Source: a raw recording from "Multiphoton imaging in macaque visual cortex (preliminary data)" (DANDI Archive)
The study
Visual cortex (V1/V2) of pig-tailed macaques was labelled with a calcium indicator by a viral vector and imaged in the living animal by two- or three-photon microscopy at several depths, while gratings of varied direction and spatial frequency were shown.

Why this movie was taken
It is one recording of a collection made to measure visual responses at different cortical depths, and was not chosen for what it shows. Male macaque 132, 4 years old; one plane 670 µm deep, three-photon excitation at 1300 nm. The single grey panel is GCaMP6s fluorescence (AAV(PHP.eB)-CAG-GCaMP6s), brighter when calcium rises in cells and their processes; fine flickering grain is imaging noise. A grating is shown for 2 s about every 3.8 s throughout (12 directions, 5 spatial frequencies), but the onset and identity of each are unknown. The clip is a 59 s excerpt of a longer recording, 201 frames about 0.3 s apart, on an estimated clock. Two raw frames are averaged per frame, with spatial smoothing and a three-frame running mean, so brief events are blurred. Contrast is fixed; motion and bleaching are uncorrected. The image was resampled to a square and may be rotated or mirrored; scale is not recorded.

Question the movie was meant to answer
Does fluorescence at this depth change during grating presentation, and if so, where and when?

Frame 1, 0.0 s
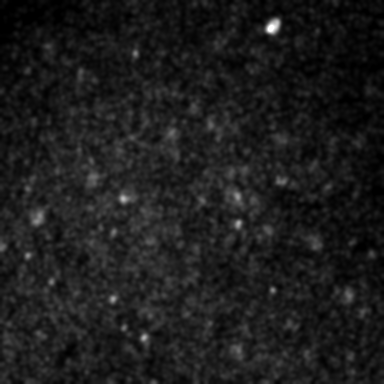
This is a slice of living macaque visual cortex 670 µm down, probably deep layer 3 or near the layer 4 border, where neurons combine input relayed from the thalamus with signals from neighbouring cortical cells. Many neurons in V1 and V2 fire preferentially for particular grating orientations, directions and spatial frequencies. Spikes open voltage-gated calcium channels, and calcium binding makes GCaMP6s brighten over a few hundred milliseconds and fade over a second or more, so each 2 s grating should raise fluorescence in the cells tuned to it, with responses blending if gratings follow closely. The CAG promoter is not neuron-specific, so some labelled cells could be glia.

At present the tissue shows sparse labelled structures over weak diffuse fluorescence, which probably comes from fine, unresolved processes. Broader, dim patches are probably cell bodies at low calcium or with modest expression; the compact points could be processes cut in cross-section, or autofluorescent lipofuscin granules, which are common in primate cortex. One isolated oval body far outshines everything else: it may be an active cell, a calcium-loaded or overexpressing one, or autofluorescent material. A single frame cannot separate activity from expression, so this is only the baseline, possibly taken mid-grating.

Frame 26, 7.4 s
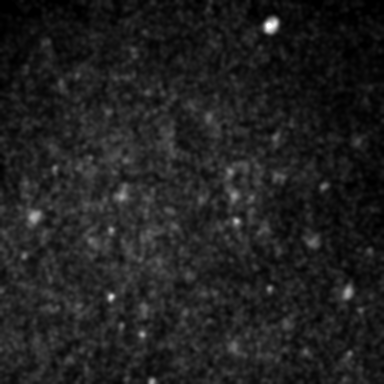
The network signal rises twice in this interval, so the tissue is not simply quiet. Between about 2.7 and 3.8 s the diffuse fluorescence increases by roughly 40% across the field, the left-edge soma about doubles and a cell body near the lower right edge brightens by more than half. The soma and the diffuse signal dip by 5.3–5.9 s and are high again at about 7.1 s. Unresolved axons and dendrites firing together with these cells would do this. In mouse V1, neuropil responds to gratings more reliably than the neighbouring somata and its fluctuations are coherent over at least 200 µm [PMC5519560]. The two rises are about 3 s apart, but about two gratings should have been shown at unknown times, so neither can be assigned to one.

Depth movement contributes. The brightest body dims at 2.4–3.0 s and recovers, and several point-like structures fade and return, probably because the tissue shifts with breathing. The sharp lower-left point, however, is brightest near 5.3 s, when the diffuse signal is already falling, so refocusing alone explains the two peaks poorly.

The brightest body never approaches the level of the other cells, which favours sustained high calcium, overexpression or autofluorescence; clipping could hide modest changes.

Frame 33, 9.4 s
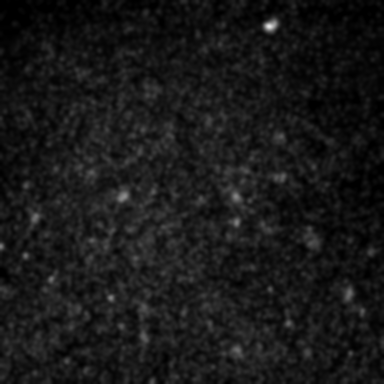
Calcium signal appears to fall first, and then the cortex shifts in depth relative to the focal plane. From about 7.7 s the diffuse fluorescence declines, and the left-edge soma loses more than a quarter of its brightness by 8.3 s, while the brightest body still holds steady; that order is what GCaMP6s decay would give after the high signal near 7 s. The diffuse signal ends about a quarter lower by 9.4 s.

Between 8.3 and 8.8 s the labelled structures jump together. Several compact points fade or vanish, a ring-like profile near the centre is lost, other points appear near the left edge, and the brightest body shrinks and dims. Breathing or a small body movement could do this, carrying thin processes out of the plane and others into it.

The lower-right cell peaks near 7.7 s, stays fairly bright across the jump and dims by 9.4 s, so either decay or defocus could explain it. A soma left of centre becomes brighter and more compact from 8.8 s, against the general dimming; it may be responding, but it changes at the jump, so better focus is equally plausible. No change can be matched to a grating.

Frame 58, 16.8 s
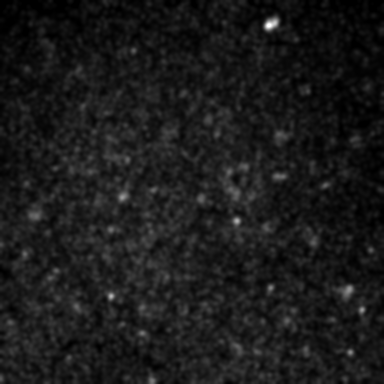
The tissue swings back to its earlier depth and then begins to leave it again, and most of this interval's brightening fits refocusing better than firing. The brightest body recovers by about 13 s and stays strong to about 15 s, the sharp lower-left point peaks near 14.8 s, and both are dimmer again by 16.5–16.8 s. The ring-like profile near the centre, lost at the jump, is clear again by 16.8 s. It may be a cell body whose nucleus excludes GCaMP6s, or labelled processes around a small vessel, and its return supports displacement rather than a calcium change.

The lower-right cell body is faint at 10.6–11.2 s, recovers by 13.0 s, peaks near 15 s and then declines. That could be a calcium rise, but it peaks with the sharpest points, so a shared focus change is likelier.

The left-edge soma is brighter at 11.8 s and again at 14.5–15.6 s, then dims, and the diffuse fluorescence has small peaks near the same times; two grating responses are possible, but the soma's shape shifts too. The soma left of centre alternates between broad and compact rather than decaying once, weakening its earlier case. About two gratings fell here, without a convincing locked response.

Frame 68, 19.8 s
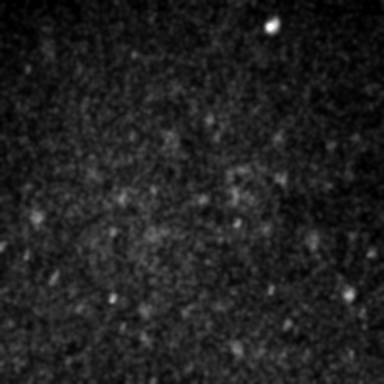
The cortex is still moving through the focal plane, but a field-wide rise in fluorescence begins in the last half second or so, the kind of change expected if many unresolved axons and dendrites become active together. Diffuse fluorescence changes little until about 19.2 s, then climbs by roughly a fifth by 19.8 s. The lower-right cell body, dim at 17.7–18.3 s, becomes rounder and almost twice as bright by 19.8 s. Part of at least one grating must have fallen here, so a visual response is possible.

Movement overlaps with this. Labelled structures shift together by a fraction of a soma width, and the brightest body and a sharp point at lower left dim and recover alongside the lower-right cell. The ring-like profile near the centre shrinks toward a blob around 18.3 s and is ring-shaped again by 19.8 s, as expected if the plane crosses different parts of it.

The soma left of centre does the opposite, strongest near 18.3–18.9 s and fading after, which fits cells at slightly different depths. Two broad, faint somata low in the field emerge by about 18.3 s and persist, probably brought into the plane by the same shift.

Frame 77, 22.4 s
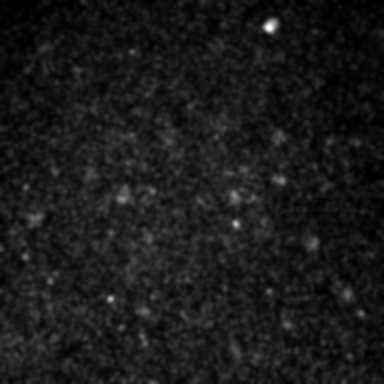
A whole-field rise in fluorescence crests at about 20.4 s and then decays, the pattern expected if calcium rises and falls together in many axons, dendrites and some cell bodies. The diffuse signal loses about a fifth by 22.4 s, and it does so across the field rather than in one patch. The lower-right cell peaks near 20.1 s and is about half as bright by 22.4 s; the left-edge soma is strongest near 20.1–20.6 s, then fades and spreads. Their shared timing and their decay over one to two seconds suit GCaMP6s.

Movement explains this less well than earlier changes. The brightest body dips near 20.6–21.2 s and is bright again at 21.8 s while the diffuse signal keeps falling, and the soma left of centre stays visible and broadens. A change in light reaching this depth remains possible, but it should scale all structures alike. The ring's upper arc weakens while the point below it stays sharp, so the plane has probably shifted as well.

A second pair of structures at lower left, drawn out into one streak at 19.8 s, separates into two points, smears and separates again, so it is probably two neighbours blurred together by movement. Without onset times the rise cannot be assigned to a grating.

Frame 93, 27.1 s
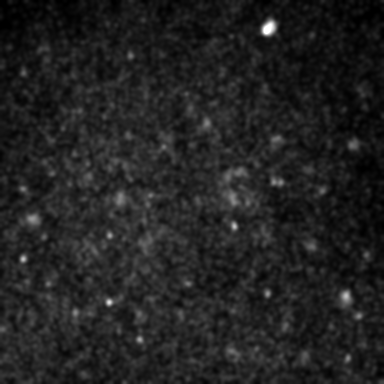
The tissue drifts out of its earlier depth and back, and then a field-wide rise in fluorescence starts that focus does not explain well. The points, the brightest body and the sharp spot below the ring weaken through about 23.3–24.8 s, then sharpen from 25.7 s and have recovered by about 26.6 s. One left-edge point is lost and returns in the same place, as expected of a fixed structure moving through focus rather than a firing cell. The broad soma at lower left does the reverse, clearest at 23.3 s and then fading.

The diffuse fluorescence creeps up during the refocus but rises steeply only from about 26.6 s, when the brightest body and the sharp lower-left point have already levelled off. The lower-right cell behaves the same way, brightening by nearly half between 26.6 and 27.1 s. A rise that follows refocusing instead of accompanying it favours added calcium, in unresolved axons and dendrites and in that cell, perhaps to a grating they prefer. A sudden gain in delivered light is less likely, because several somata, including the soma left of centre, barely change.

Without onset times, the rise cannot be tied to a grating.

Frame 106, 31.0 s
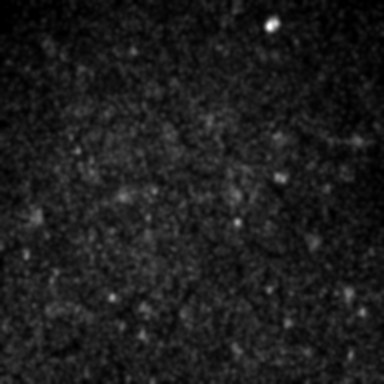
The field-wide fluorescence reaches its highest level so far and then decays over about three seconds, which fits calcium rising and falling in many unresolved axons and dendrites. The diffuse signal crests near 27.7–28.0 s, about two-thirds above its low near 24 s, and has lost roughly a fifth of that peak by 31.0 s. The lower-right cell is bright from 27.1 to about 28.6 s, then softens and is weak by 31.0 s. Their shared timing could mean a local response to one grating.

The rise and the first part of the fall happen while the brightest body and the depth of the plane barely change, to about 29 s. After that the plane does shift, with the brightest body and several compact points weakening, so the later fall probably mixes decay with defocus.

The soma left of centre is brightest around 29.8–30.4 s while the point below it nearly disappears. This cell also brightened near 18.3 s as its neighbours dimmed, so it probably lies at a slightly different depth, although a separate calcium rise remains possible. By 31.0 s a thin process seems to run from a small body near the right edge, perhaps a dendrite entering the plane. About one grating should have fallen here, but its timing is unknown.

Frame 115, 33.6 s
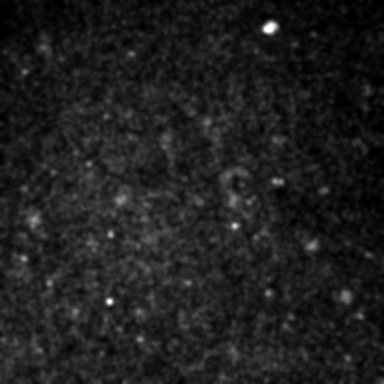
The cortex comes back to its earlier depth, and refocusing explains most of the brightening; no cell shows a separable response, although part of at least one grating should have fallen here. The point below the ring nearly vanishes at 31.9 s, returns by 32.5 s and is sharp by 33.6 s, while the ring reappears from about 32.7 s. The right-edge process is lost by 31.9 s, so it was probably a neurite briefly crossing the plane.

The soma left of centre is again out of step, compact and brightest at 31.9–32.5 s, then broader. This repeated opposition favours a cell centred at another depth over repeated firing.

The lower-right cell becomes rounder and brighter by about 33.0 s, and the soma above it by 33.6 s. Calcium may contribute, but neighbouring points and the brightest body recover alongside them. Diffuse fluorescence left of centre also rises slightly by 33.6 s, which could be neuropil activity but shares the same confound.

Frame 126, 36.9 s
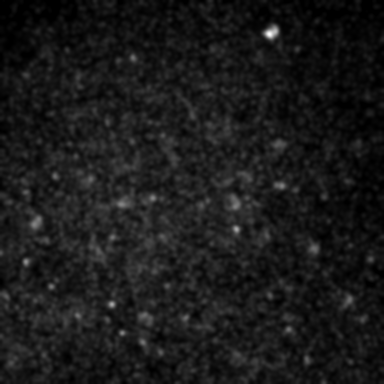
Tissue excursions paced like breathing dominate this interval, and no cell shows an isolable visual response although about one grating should have fallen here. Labelled structures shift together at 34.2–34.8 s, return by 35.4–35.7 s, then shift again by 36.3–36.9 s, a cycle of about 2.3 s. That is clearly shorter than the 3.8 s between gratings, so with onset times the two rhythms could be told apart. A faint soma just above the one left of centre appears, fades and faintly reappears with the shifts, while the point below does the reverse. The soma left of centre is compact at the return and broader in each excursion. Such repeatable, position-linked changes indicate different optical slices through the same cells.

Diffuse fluorescence does not follow this cycle. It is strongest at about 33.9 s, falls by 34.8 s and stays low, without recovering at the return. The left-edge soma is brightest near 34.2 s and falls by about a third by 36 s. Over those two seconds the brightest body hardly dims, so falling calcium is a reasonable explanation; the sharp lower-left point fades only toward 36.6 s, as the plane shifts.

By 36.9 s the ring has lost most of its outline and a short neurite-like segment crosses the upper centre, consistent with a new depth. The lower-right cell also ends weaker.

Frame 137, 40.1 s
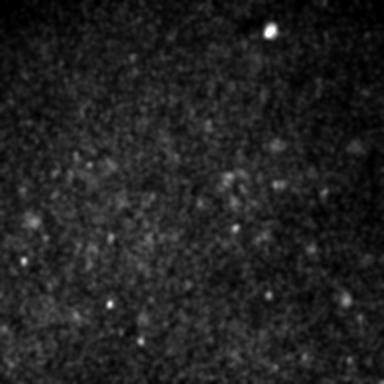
A field-wide rise in fluorescence joins the breathing-paced movement at the end of this interval, and the lower-right cell body rises with it. Diffuse fluorescence shows a small bump and dip as the tissue shifts at 38.1–38.4 s and returns by 38.9–39.5 s. From about 39.5 s it then climbs well beyond that range, by more than a tenth in 0.6 s. The lower-right cell is faint through 38.4 s and brightens steadily to 40.1 s.

Activity in unresolved axons, dendrites and this one cell would produce such a shared rise. A slower depth drift is the main alternative: the soma left of centre fades over the same period, the left-edge soma broadens, and the upper-centre neurite is gone. Against that, the brightest body and the sharp lower-left point are already strong by 38.4 s, before the rise begins.

Other changes follow the movement. The ring is clearest in the first shift and its upper-left part is bright in the second, while a small point beside the lower-right cell strengthens in both and weakens between. About one grating should have fallen here, but none can be matched to this rise.

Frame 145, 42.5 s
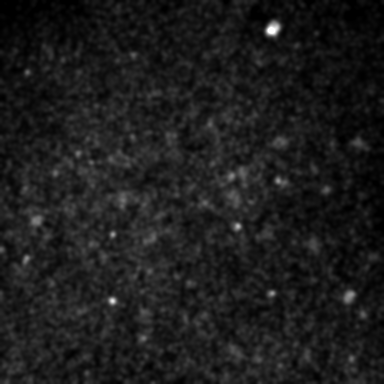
The field-wide fluorescence and the lower-right cell body peak together and then begin to fall, as expected of a shared calcium rise. Diffuse fluorescence crests near 40.4–40.7 s and loses almost a fifth by 42.2 s, a decline that starts by about 41 s, before the tissue shifts sideways near 42.2 s. The lower-right cell is brightest at about 40.7–41.0 s, up by some two-fifths from 40.1 s, a step taken while the brightest body and the plane's depth change little. It falls by about a fifth by 42.5 s but stays well above its level at 38 s, which a prolonged GCaMP6s response could produce. It also becomes rounder, so the plane may be cutting nearer its middle.

Depth movement explains much of the rest. One left-edge point nearly vanishes around 41.0–41.3 s and only partly recovers, as the point right of it sharpens and the soma left of centre reappears. The point below the ring dips and returns, and the ring loses its clear outline. Part of at least one grating fell here, but neither the rise nor its decay can be assigned to it.

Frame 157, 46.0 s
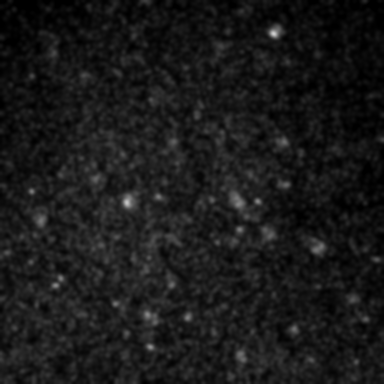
The cortex moves to a distinctly different depth, replacing much of the labelled population in view, and this explains most of the change. The sharp lower-left point fades from 43.7 s and is almost lost by 45.4 s. The compact left-edge point is sharpest at 43.7 s, then disappears. By 46.0 s a close pair of points and several cell bodies right of centre and low in the field stand out, while the brightest body dims. Fixed structures entering and leaving the plane would do this; simultaneous activation of so many cells is less likely.

The lower-right cell holds its brightness until about 44.2 s, then falls to a faint patch. GCaMP6s decay is possible, but the loss coincides with the shift, weakening its case for a prolonged response. The soma left of centre instead brightens from 43.7 s and is compact and strong by 46.0 s, repeating its opposition to neighbours; calcium may add to that. Diffuse fluorescence falls after 44.2 s. About one grating fell here, without an attributable response.

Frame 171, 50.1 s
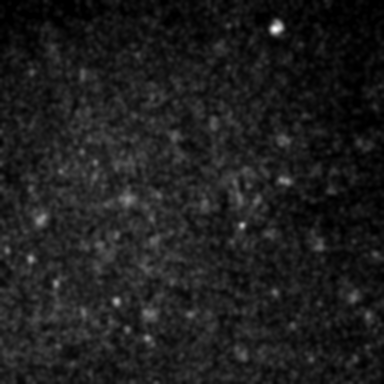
The cortex returns in steps to its earlier depth, undoing most of the population change seen at 46.0 s. The cell bodies right of centre that had come into view weaken from about 46.6 to 47.5 s and are faint or broken up by 50.1 s. Meanwhile the brightest body recovers, the point below the ring sharpens and partial ring arcs reappear. That reversal supports fixed structures crossing the plane rather than a shared burst of firing.

The soma left of centre peaks around 46.0–46.6 s, dips by 47.5 s, partly recovers at 48.1–48.7 s, then becomes broad and dim. GCaMP6s decay could contribute, but the rebound and broadening fit movement through its depth better.

The lower-right cell stays faint until about 48.7 s and is brighter by 49.6–50.1 s, as nearby structures refocus, so its earlier dimming was probably mostly displacement. The left-edge soma also brightens, from 47.5 s, without a clear decay. About one grating fell here, with no attributable response.

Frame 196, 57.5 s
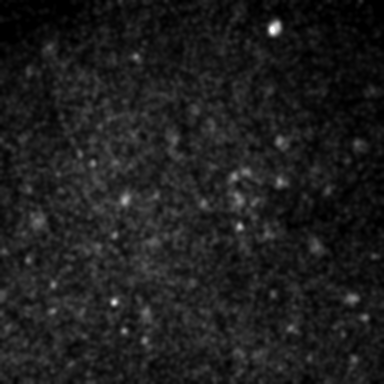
The cortex stays near its earlier depth with smaller shifts, and near the end the left-edge soma and the diffuse fluorescence rise and fall together, the interval's best hint of a calcium response. The soma fades and narrows through 53.7–55.2 s, is much larger and brighter at 56.0–56.3 s, then is dim and diffuse by 57.5 s. The diffuse signal crests slightly later, near 56.6 s, and is declining by 57.5 s, most strongly on the side of the field where this soma lies. A fall in little more than a second is not too fast for the indicator: in mouse V1, virally expressed GCaMP6s loses half its signal in about 0.5 s [PMC4177405]. The soma's outline also changes, so defocus remains an alternative. The smaller ripples in diffuse signal at 50.7 and 52.8 s are spaced like the breathing movement and probably come from it.

The soma left of centre alternates between flattened and compact and ends bright alongside the sharp lower-left point, so its opposition to its neighbours is not consistent. The lower-right cell dims by 51.3 s, recovers, then flattens, without a clear transient.

By 57.5 s the ring resolves into separate bright spots around a dark middle and is wider than nearby somata, which favours several labelled structures, perhaps around a small vessel, over one cell body. About two gratings fell here, yet no response can be attributed to either.

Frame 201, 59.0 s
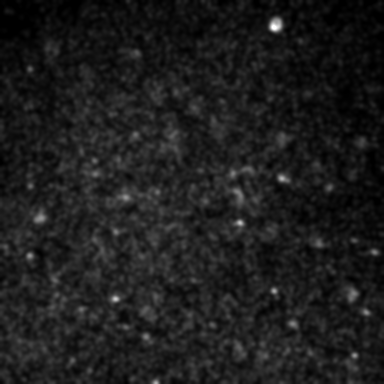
The cortex shifts slightly through the focal plane again, and no cell makes a separable calcium response in this last stretch, which contains at most part of one grating. The diffuse fluorescence continues to fall to about 58.4 s, as decay from its recent crest would give, but the sharp lower-left point and the point below the ring weaken too, and all partly or fully recover by 59.0 s as the labelled structures drift together.

The soma left of centre fades through 58.4 s and stays broader and dimmer. GCaMP6s decay could contribute, but that cell has broadened this way in earlier shifts. The left-edge soma brightens a little by 58.4 s and is more compact at 59.0 s, so defocus contributed to its dimming at 57.5 s. The ring's spots now look like short curved segments, compatible with processes around a small vessel.

Over the whole clip, the clearest candidate activity is a set of field-wide rises, near 4, 7, 20, 28, 41 and 57 s, most of them shared by the lower-right or left-edge soma. They do not recur at the 3.8 s grating interval, and they do not follow the roughly 2.3 s breathing movement. Calcium in unresolved axons and dendrites probably contributes, evoked or spontaneous, but deciding which would need stimulus times and correction for movement, including in depth.

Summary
This plane of macaque visual cortex contains sparse GCaMP6s-labelled cell bodies and processes within weak diffuse fluorescence, probably from unresolved axons and dendrites. Spiking lets calcium into neurons, and GCaMP6s brightens quickly and fades over a second or more, so a grating should raise signal in cells tuned to it.

Two kinds of change overlap over 59 s. The tissue moves: labelled structures shift together about every 2.3 s, probably with breathing, and slower depth excursions swap what is in the plane. Points and the ring fade at the 8.3–8.8 s jump and largely recover by 15 s; the largest excursion, near 46.0 s, replaces many visible structures and reverses by 50.1 s. Separately, the diffuse fluorescence of most of the field rises and decays over one to a few seconds, near 4, 7, 20.4, 28, 40.7 and 56.6 s. The largest, at 28 s, reaches about two-thirds above its low near 24 s, and its steep part follows the refocusing rather than accompanying it. The lower-right cell peaks with the rises at 20, 27–28 and 41 s; the left-edge soma peaks near 4, 7, 20 and 56 s. Most other cells show no clear calcium transient, and the brightest body persists throughout, though not at constant brightness.

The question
Partly. Fluorescence does change at this depth, most clearly as field-wide rises near 4, 7, 20, 28, 41 and 57 s, together with the lower-right or left-edge soma. Whether it changes during gratings is not answered. Presentation times are unknown, and these rises show no regular recurrence at the 3.8 s grating interval, whereas field-wide signal at 350 µm, in another recording from this animal and one from a second, does show a rhythm near 3.8 s. Responses to only some gratings, or spontaneous network activity, would both look irregular. Movement is a partial explanation: a focus estimate from the fixed structures accounts for about half of the diffuse variation, and at similar depth the signal can be high or low. Changes in delivered light are not excluded, but the rises are uneven across the field and across cells. This is no evidence that the cortex was unresponsive: brief, weak or narrowly tuned responses could be hidden by averaging and noise.

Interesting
1. The field-wide rises could be neuropil activity. In mouse V1, neuropil responds to gratings more reliably than somata and fluctuates coherently over at least 200 µm [PMC5519560]. Confidence is moderate for a calcium contribution and low for visual drive. Imaging aligned to gratings and blank trials, with depth correction, would separate evoked, spontaneous and motion-related change.

2. The lower-right cell rises beyond its local background at about 20.1, 27.4 and 40.7 s, the last two while depth changes little. It could be a neuron that joins the network events; confidence is low to moderate, because it also becomes rounder, as expected if the plane cuts nearer its middle. Fast volume imaging of that cell would test this.

3. The ring near the centre shows a dark middle at 19.8 s and 33.6 s, and short curved segments at 59.0 s, and is more than twice as wide as nearby somata. Labelled processes around a small vessel, possibly glial endfeet given the CAG promoter, are plausible; a single cell body with an unlabelled nucleus is less likely. Confidence is moderate for several structures and low for endfeet. A z-stack with a vascular dye, then staining for GFAP or aquaporin-4, would test this.

4. The oval body far outshines every other structure throughout. It could be an overexpressing or calcium-loaded cell, or autofluorescent material; persistence argues against one visual response, but its identity is uncertain. Unsaturated imaging across emission bands, followed by histology for GCaMP6s and lipofuscin, could distinguish these.

